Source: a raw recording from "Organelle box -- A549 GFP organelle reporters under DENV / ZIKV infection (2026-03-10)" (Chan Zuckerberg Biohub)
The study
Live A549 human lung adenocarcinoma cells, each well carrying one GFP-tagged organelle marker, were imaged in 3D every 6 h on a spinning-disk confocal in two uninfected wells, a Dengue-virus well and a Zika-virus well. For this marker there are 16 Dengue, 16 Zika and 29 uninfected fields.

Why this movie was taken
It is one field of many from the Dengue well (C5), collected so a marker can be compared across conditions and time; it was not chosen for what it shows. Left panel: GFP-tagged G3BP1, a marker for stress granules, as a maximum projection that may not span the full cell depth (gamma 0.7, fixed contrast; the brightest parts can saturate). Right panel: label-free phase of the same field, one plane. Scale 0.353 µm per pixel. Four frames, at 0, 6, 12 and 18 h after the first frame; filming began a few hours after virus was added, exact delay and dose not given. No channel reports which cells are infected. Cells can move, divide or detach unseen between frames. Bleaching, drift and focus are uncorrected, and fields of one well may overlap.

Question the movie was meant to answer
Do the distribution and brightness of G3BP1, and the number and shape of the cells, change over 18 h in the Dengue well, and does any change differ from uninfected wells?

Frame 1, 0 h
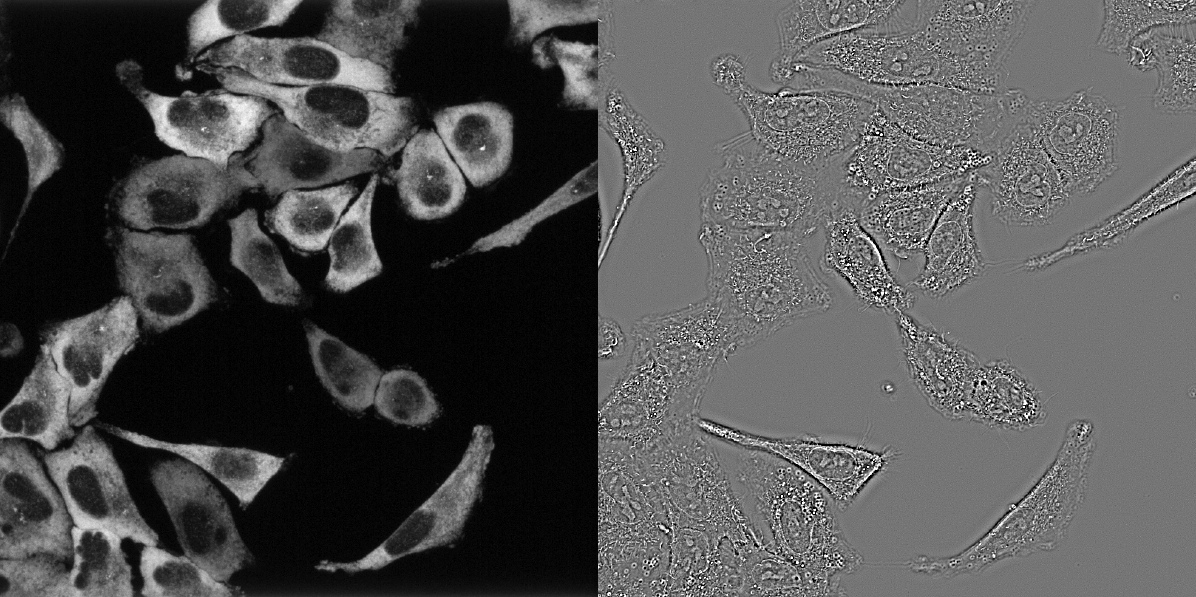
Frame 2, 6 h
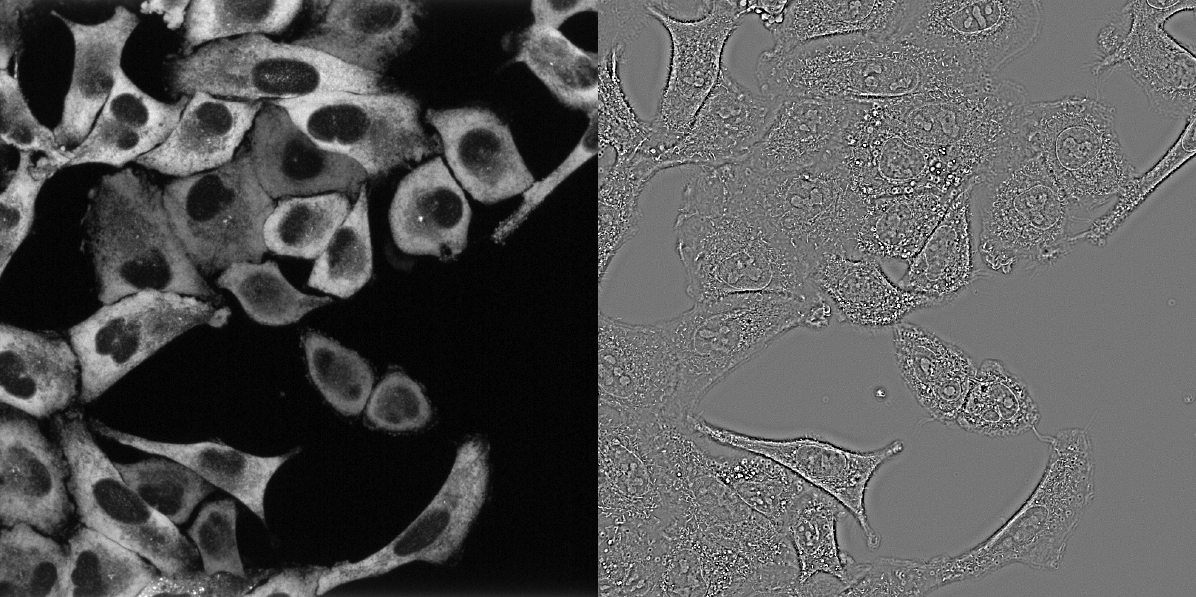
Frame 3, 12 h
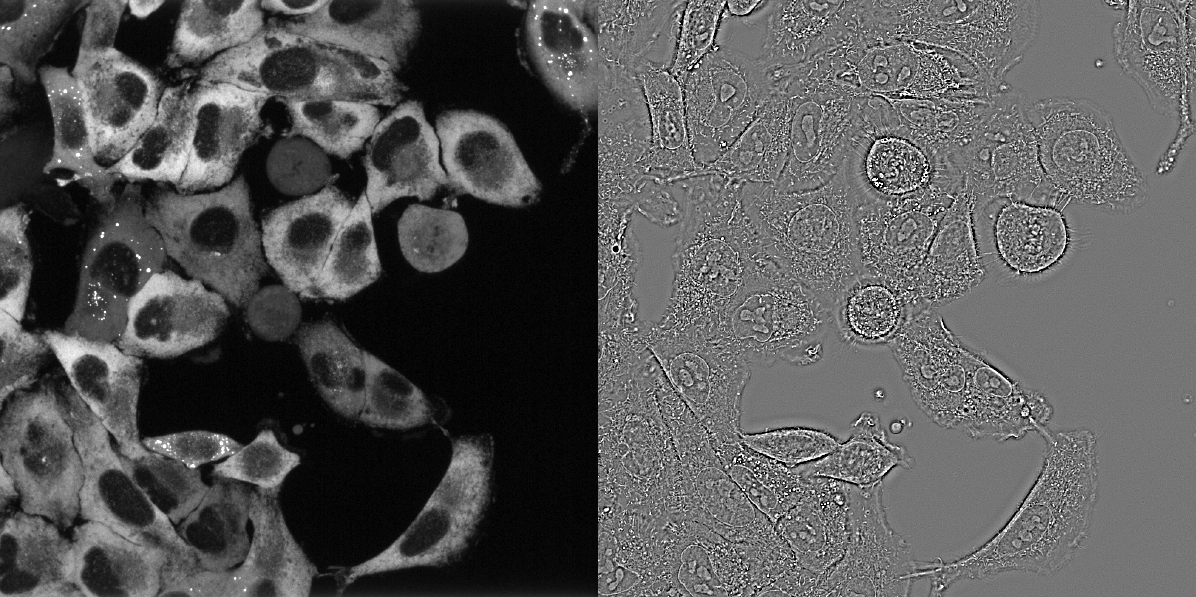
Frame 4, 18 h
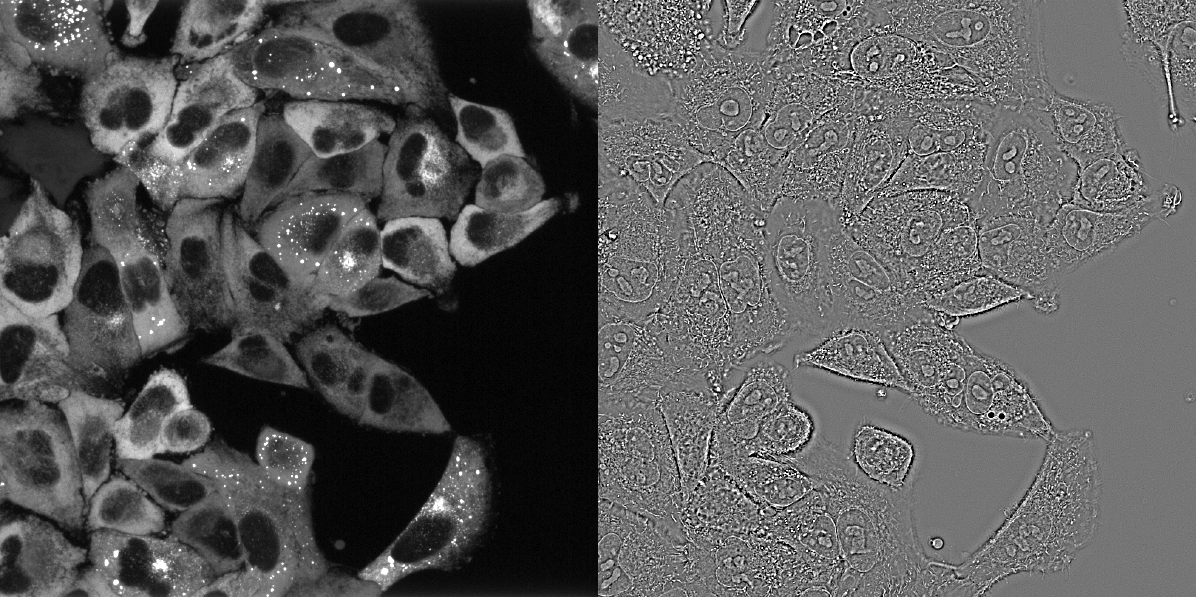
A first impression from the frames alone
Late, cell-by-cell G3BP1 condensation in a Dengue well, in cells that stay attached. Frames: one granular cell at 6 h, about six at 12 h and about ten at 18 h, next to neighbours that stay smooth. Three trackable cells were smooth through 12 h and granular at 18 h. The earlier notes report no such cell in four uninfected fields. Established: flaviviruses are often reported to suppress stress granules, but late PKR activation in A549 is also reported. Inference: a minority of infected cells escapes suppression, or RNase L bodies form. Infection status, pathway and a well effect are unresolved.

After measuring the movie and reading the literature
Stress-granule protein clumps in some virus-well cells
Over 18 hours some lung cells in a Dengue-exposed well gathered a stress-granule protein into bright droplets; this was seen in 3 of 3 Dengue fields and the 1 Zika field examined and in 0 of 2 uninfected fields, but which cells were infected, and why the droplets formed, is untested.

What cannot be tested comes first: no channel marks infection, p-eIF2alpha or RNase L, each virus has one well, and no mock-inoculated well is described. Cause and mechanism are therefore inference.

What is seen is clear. In the Dengue-well field no cell is granular at 0 h, one at 6 h, about five or six at 12 h and about ten to thirteen at 18 h, beside smooth neighbours (by eye, unblinded). Three of three tracked cells are smooth through 12 h and granular at 18 h, still spread in phase (1, 30). A stringent spot density rises from 4.18 to 12.73, and dense tiles from 5/54 to 32/75 (35). It repeats in 2 of 2 further Dengue fields (8.07, 11.13) and the Zika field (15.81); 2 of 2 uninfected fields end at 1.38 and 1.78 with no dense tile (7-10, 13, 35).

Some measurements do not agree. Looser detectors separate virus from control poorly, and one rises in a control (12, 17, 23); the stringent one was chosen after them. Bright area falls with time in the virus fields (35). Constant mean signal during condensation appears in one of two crops; the other fell from 78.9 to 66.9 (35). Virus fields are denser at 18 h, but the Zika field at 6 h has 10.73 spots at the density where a control has 1.38 (12, 35). Not every granular cell looks healthy: one in DENV_15 is ragged (7).

The best explanation, about 75%, is known antiviral condensation of G3BP1. The nearest paper opened, PMC10830107, reports granules in about 10% of Zika- and 40% of West Nile-infected A549 cells at 24 h (28; its Fig. 6A caption says RNase L-knockout). Dengue activates RNase L in most, not all, infected A549 (29), and RNase L gives small round bodies (25). Which type these are is not resolved. Escape from viral suppression is untested; Huh7 reports of few granules (26, 38) concern another cell line.

A second pattern is a juxtanuclear mass of puncta (13, 30, 34, 36). In one DENV_15 pair, two cells appear to go from scattered granules to a mass between 12 and 18 h; two neighbours gain a mass with no scattered stage sampled (34), and a Zika-well cell keeps scattered granules (10). Projection may stack puncta, so this stays a lead at about 10%. Projection can also hide granules, but would hardly create droplets only in virus fields.

What is left as new is modest: same-cell, live onset in a Dengue well. Blind scoring of all 61 fields, replicate and mock wells, dsRNA and p-eIF2alpha staining and knockouts would settle it.

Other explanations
Percentages for 1, 2, 4, 5, 6 are shares of all outcomes.
1. PKR-eIF2alpha stress granules only, about 33%. For: reported in ZIKV/WNV-infected A549 (28). Against: images there are RNase L-knockout; granules here are small and round.
2. RLBs, or RLBs with SGs, about 42%. For: dsRNA gives RLBs in A549 (25). Against: large granules and juxtanuclear masses are not typical; genotype of this line not stated.
3. Pattern B only: G3BP1 at viral replication sites or with sfRNA, about 20% for that pattern. For: G3BP1 with dsRNA in ZIKV Huh7 (26), with DENV-2 RNA in Huh7 (38). Against: not enriched in WNV/ZIKV replication organelles in A549 (28).
4. Well or inoculum effect without infection, about 17%. For: one well per virus, no mock inoculum stated. Against: 2/2 virus wells and 0/2 control wells, starting after 0 h.
5. Crowding, phototoxicity or death, about 6%. For: virus fields are denser at 18 h (cell area 0.57-0.67) than controls (0.50-0.53); some ragged granular cells (7, 36). Against: ZIKV_9 at 6 h has area 0.54 and 10.73 spots, uninfected1_2 at 18 h has area 0.53 and 1.38 (12, 35).
6. Focus, projection or display, about 2%. Fixed contrast; smooth and granular cells share frames. Projection that misses depth could hide granules and change counts, and can stack separate puncta into an apparent juxtanuclear mass, but would hardly create round droplets only in virus fields. The 6 h interval hides intermediate steps.

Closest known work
Nearest: PMC10830107 (opened): A549, G3BP1 granules in about 10% of ZIKV- and 40% of WNV-infected cells at 24 h, p-eIF2alpha positive. Differs: fixed cells, ZIKV/WNV for granules (DENV for rRNA cleavage), Fig. 6A RNase L-knockout. Left as new: Dengue, living cells, same-cell onset at 6 h steps; a new case, not a new kind.
PMC8177694 (opened, 24, 29): DENV-2 in A549, RNase L active in most but not all infected cells at 48 h. Differs: RNA FISH; no G3BP1 granule counts in the passages read.
PMC7008361 (opened, 25): RLBs in A549, live PABPC1 imaging. Differs: poly(I:C), not virus.
PMC6613768 (opened, 26): ZIKV in Huh7, SGs in about 1-25% of infected cells by marker (mock below 10%), arsenite SGs suppressed, G3BP1 colocalises with dsRNA. Differs: cell line, fixed.
PMC4081823 (opened, 38): DENV-2 in Huh7, no or slight SG induction; G3BP1 colocalises with viral RNA. Differs: cell line, little SG formation.
PMC8857493 (not opened; listing): flavivirus uses VCP-NPL4 to dissolve SGs. A lead only.
Ruggieri 2012 (HCV, oscillating SGs), seen only as a reference; not opened.

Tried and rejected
Three looser spot detectors pick up cell edges, filopodia and normal perinuclear dots and separate virus from control poorly; their contrary numbers are in the observation details. The stringent detector of a check was chosen after seeing those results and the images, so it is not an independent test; it does find the cells seen by eye. Bright-area fraction (35) runs against the effect because bright smooth cells dominate it and they dim with time. FWHM (17) mixes background with granules and is near the resolution limit. Same-cell crops are rectangles, not segmented cells. Whole-cell segmentation, blind counts and a nucleus-to-cytoplasm ratio were not done. Folders other8 and other9 were listed in /data (12) but not opened under the five-movie limit, so were not used.

